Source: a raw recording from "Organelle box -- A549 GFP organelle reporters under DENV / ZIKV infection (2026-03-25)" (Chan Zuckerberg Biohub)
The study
Live A549 human lung adenocarcinoma cells, each well carrying one GFP-tagged organelle marker, were imaged in 3D every 6 h on a spinning-disk confocal. The wells were uninfected (two replicate wells), Dengue-virus-infected or Zika-virus-infected.

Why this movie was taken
It is one of 9 fields from the Zika well (D4) with the SLC3A2 marker, part of a collection pairing organelle reporters with label-free phase across infection conditions. Nobody chose it for what it shows. Left panel: GFP-tagged SLC3A2, a plasma membrane marker, in grey. Right panel: label-free phase of the same field, one plane, reconstructed from brightfield. 0.353 µm per pixel. Four frames, at 0, 6, 12 and 18 h after the first frame; filming began a few hours after virus was added, exact delay and dose not given. No channel reports which cells are infected. GFP is a maximum projection that may not span the cells' whole depth, shown with gamma 0.7 and fixed contrast; the brightest parts can saturate. No correction for bleaching, drift or focus was added. Cells can move, divide or detach unseen between frames. Fields of one well may overlap and are not independent replicates.

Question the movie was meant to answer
In a well given Zika virus, do the SLC3A2 signal, cell shape or cell layer change over 18 h, and if so how?

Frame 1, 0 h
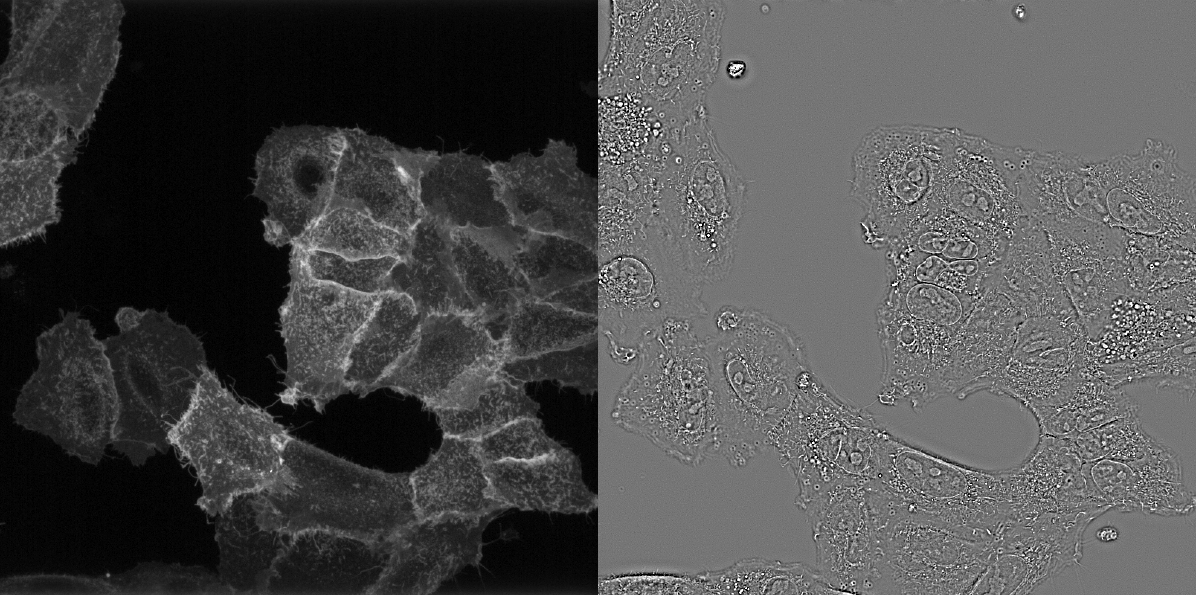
These A549 cells are lung epithelial cells growing as spread, adherent islands with open substrate between them. SLC3A2 (CD98 heavy chain) is a surface glycoprotein that carries amino acid transporters such as LAT1 to the plasma membrane and also binds β-integrins, so the tagged protein outlines both the nutrient-import surface and cell shape. In other work, Zika enters by endocytosis and replicates on ER membranes, and A549 cells are permissive. Later stages can bring ER-derived vacuoles, rounding and death. The experiment asks whether such stress reaches the surface marker, cell shape or layer.

At this point the cells look largely intact. SLC3A2 is concentrated where neighbours abut, with two membranes side by side, and on short surface protrusions, probably microvilli. Fine filopodia or retraction fibres extend from free edges. The dark patch over one nucleus is probably where the projection misses the raised cell top. Marker level differs between neighbours, and some spread cells at the left, clear in phase, show almost no signal, so dim cells cannot be taken as infected. Phase shows flat cells with nuclei and nucleoli; two are packed with vesicles or droplets, which could reflect lipid storage, stress or infection. A smooth concave margin around the central gap suggests tension along that edge.

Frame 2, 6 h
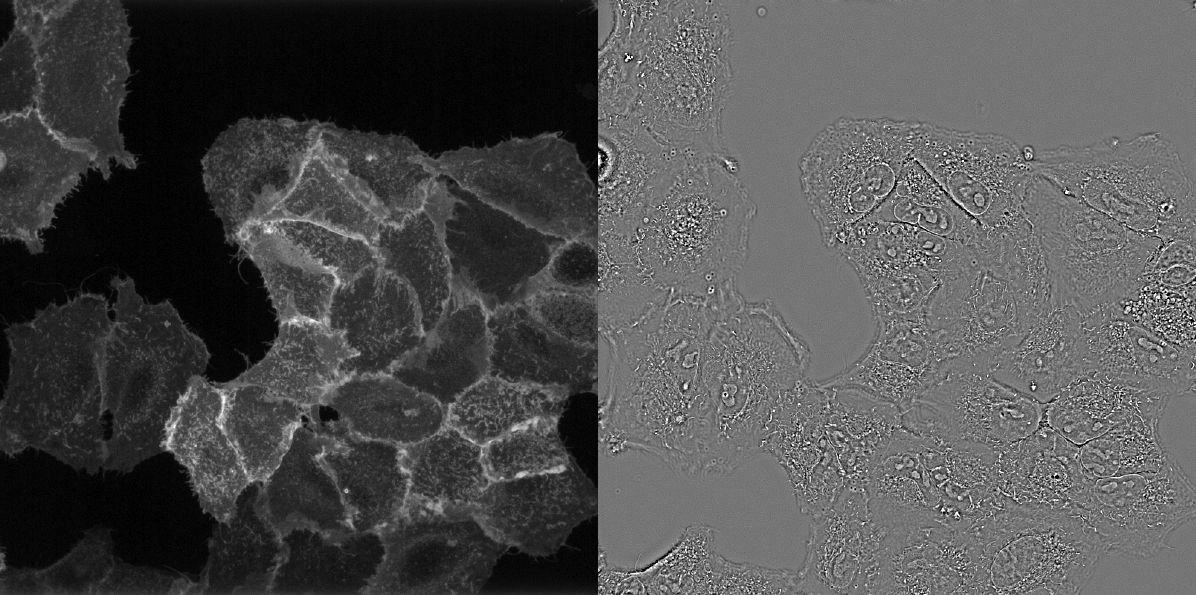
The epithelial island is still migrating and joining up rather than breaking apart. Over these 6 h the cells have moved into the central gap and nearly closed it: neighbours now meet along SLC3A2-rich borders, leaving only tiny openings crossed by thin membrane bridges. Ragged, smooth-surfaced lamellae appear to overlap adjacent cells, their stacked membranes probably adding brightness. This points to Rac- and actin-driven crawling, although contraction along the earlier curved edge could have helped, and 6 h spacing hides the route. The island's upper-left cells have also extended outward, and the pair to its left has spread.

SLC3A2 remains on borders and microvilli-like projections, with no obvious move to the cell interior. Slight dimming in some cells could come from spreading, bleaching or cell replacement. Phase still shows flat cells with clear nuclei and at least one vesicle-packed cell at the right, without widespread rounding. Any infection present has not visibly stopped adhesion or motility here.

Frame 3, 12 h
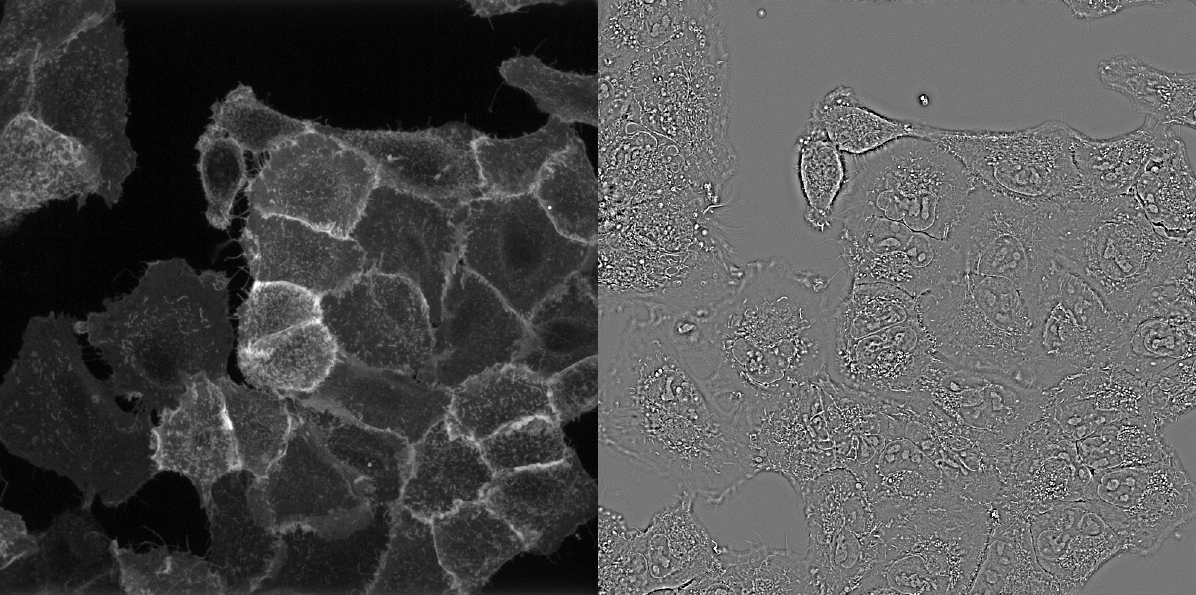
The island is remodelling through cell movement, local retraction and probably division. The broad upper-left cell at 6 h has given way to two small, thick cells with strong phase edges, tied to the island by retraction fibres. They could be daughters that have not respread, or cells contracting under stress or infection; uninfected fields also contain such compact, fibre-tethered cells, so the shape alone does not point to virus. Lower on the same edge, two dome-like cells share a straight border, each with its own nucleus, suggesting recent sisters. Their bright SLC3A2 and dense microvilli probably reflect membrane gathered on compact, taller cells, not necessarily more protein.

The left-hand pair has separated, and one cell has moved up toward the island while staying spread. The tiny central openings have closed, but narrow gaps with membrane bridges now sit between other neighbours, so junctions are being rearranged while the layer as a whole covers more substrate. In the separate far-left group, smooth curled outlines have appeared in phase inside otherwise spread cells; they could be early vacuole walls or membrane folds. SLC3A2 still marks borders and microvilli with no clear shift inside, and nothing in this field reports which cells are infected.

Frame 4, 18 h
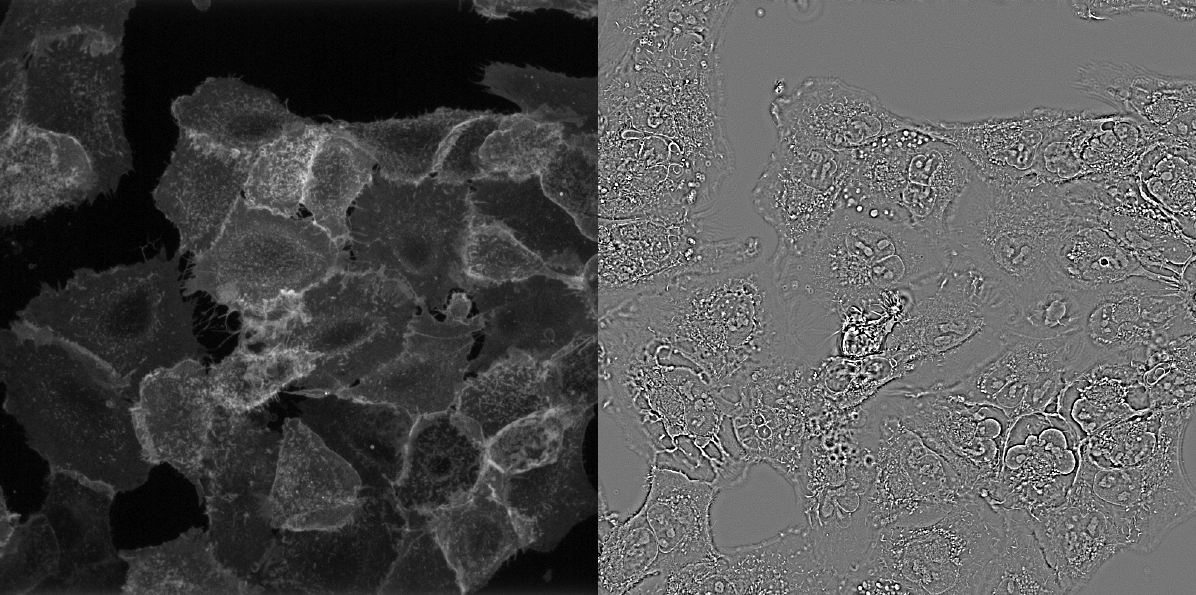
Cell fates now diverge: some cells respread, at least one collapses, and several develop large clear spaces inside. Broad, flat cells occupy the site of the two compact upper-left ones, which favours recent daughters or a passing contraction over dying cells. At the dome-like pair's site, a ragged, perforated SLC3A2 patch trails retraction fibres, and a shrunken, high-contrast body in phase lies within it. One of the pair has probably lost adhesion and may be dying; the other may be the elongated cell beneath. A few small SLC3A2-rimmed rings nearby, one over bare substrate, are probably blebs or shed vesicles.

In at least four cells, most clearly an adjoining group at lower right, a smooth, organelle-free space up to about 9 µm wide separates the SLC3A2-marked border from a scalloped core of nucleus and organelles. These are probably large vacuoles, though cytoplasm drawn back from a thin margin could look alike. Similar spaces appear at this time in two other fields of the Zika well but not in three uninfected fields. That fits the ER-derived vacuoles known from Zika infection (PMC6971992), but the link is an association.

The layer still covers slightly more area, despite small gaps between neighbours. SLC3A2 still marks surfaces and microvilli; its brightest parts are about 10% dimmer than at 12 h outside the collapsing pair, perhaps from thinning or looser contacts.

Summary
A549 cells form a loose epithelium in which adhesion and actin-driven crawling are constantly renegotiated. SLC3A2, an amino acid transporter subunit and integrin partner, marks their surface, neighbour borders and microvilli-like projections. At 0 h the cells were spread in islands around a central gap of about 1,000 square µm. By 6 h they had moved in and nearly closed it, so adhesion and motility were working. By 12 h two compact cells hung at the island's upper-left edge, a bright, dome-like pair, probably recent sisters, sat lower down, and smooth curled outlines had appeared in the far-left group. By 18 h broad, flat cells occupied the upper-left site, consistent with respreading. At the pair's site a shrunken body lay within a perforated, SLC3A2-rich membrane patch, so one cell had probably collapsed. Several cells had gained clear, probably vacuolar spaces around a scalloped core, and small gaps lay between neighbours. Most cells remained spread and SLC3A2 stayed mainly at the surface. Six-hour spacing makes cell identities and divisions inferences.

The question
Partly answered. SLC3A2 keeps its surface pattern in all four frames, but its mean level over cells falls by about 15% over 18 h. Three uninfected fields imaged alike ranged from slight dimming to brightening, as did two other fields of the Zika well, so neither shared bleaching nor a well-wide viral effect explains it; thinning, looser contacts or a changing mix of cells could. Cell shape changes locally: compact cells at 12 h, also seen without virus, then a probable collapse and clear intracellular spaces at 18 h. The latter are the best candidate for a Zika effect: they occur in all three Zika fields examined and in none of three uninfected fields at 18 h. This remains an association from one Zika well, with no marker of infected cells, and dose and exact delay unknown. The layer closes its central gap and keeps gaining covered area through 18 h; small openings between neighbours also occur in uninfected fields. There is no general detachment.

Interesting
1. Large clear spaces become conspicuous at 18 h in several cells, with smooth curled outlines in the far-left group from 12 h. They lie inside the SLC3A2-marked border, and their inner scalloped walls carry no matching SLC3A2 rim, which weakly disfavours plasma-membrane-derived vacuoles. Zika can cause ER-derived vacuoles and paraptosis-like death (PMC6971992). I am confident they increased, fairly confident they are vacuoles, and unsure of their origin. Imaging ER and nuclear markers, with viral NS3 or envelope staining and mock wells, would test this.

2. One of the dome-like cells probably collapsed within 6 h, leaving ragged membrane attached to its neighbours and a few SLC3A2-rimmed rings. This could be death or failed respreading after division; confidence is moderate for collapse, low for cause. In other work, low-dose Zika caused no evident death of wild-type A549 cells over six days unless RIG-I was removed (PMC7349056), so a viral cause should not be assumed. Imaging every 10 minutes with caspase and membrane-integrity dyes would separate these.

3. Some cells at the left, clear in phase, show almost no SLC3A2 signal from 0 h onward. A mixed or silenced reporter population is likely, though limited projection depth could contribute. Total SLC3A2 antibody staining and full z-stacks would distinguish tag loss from protein loss.

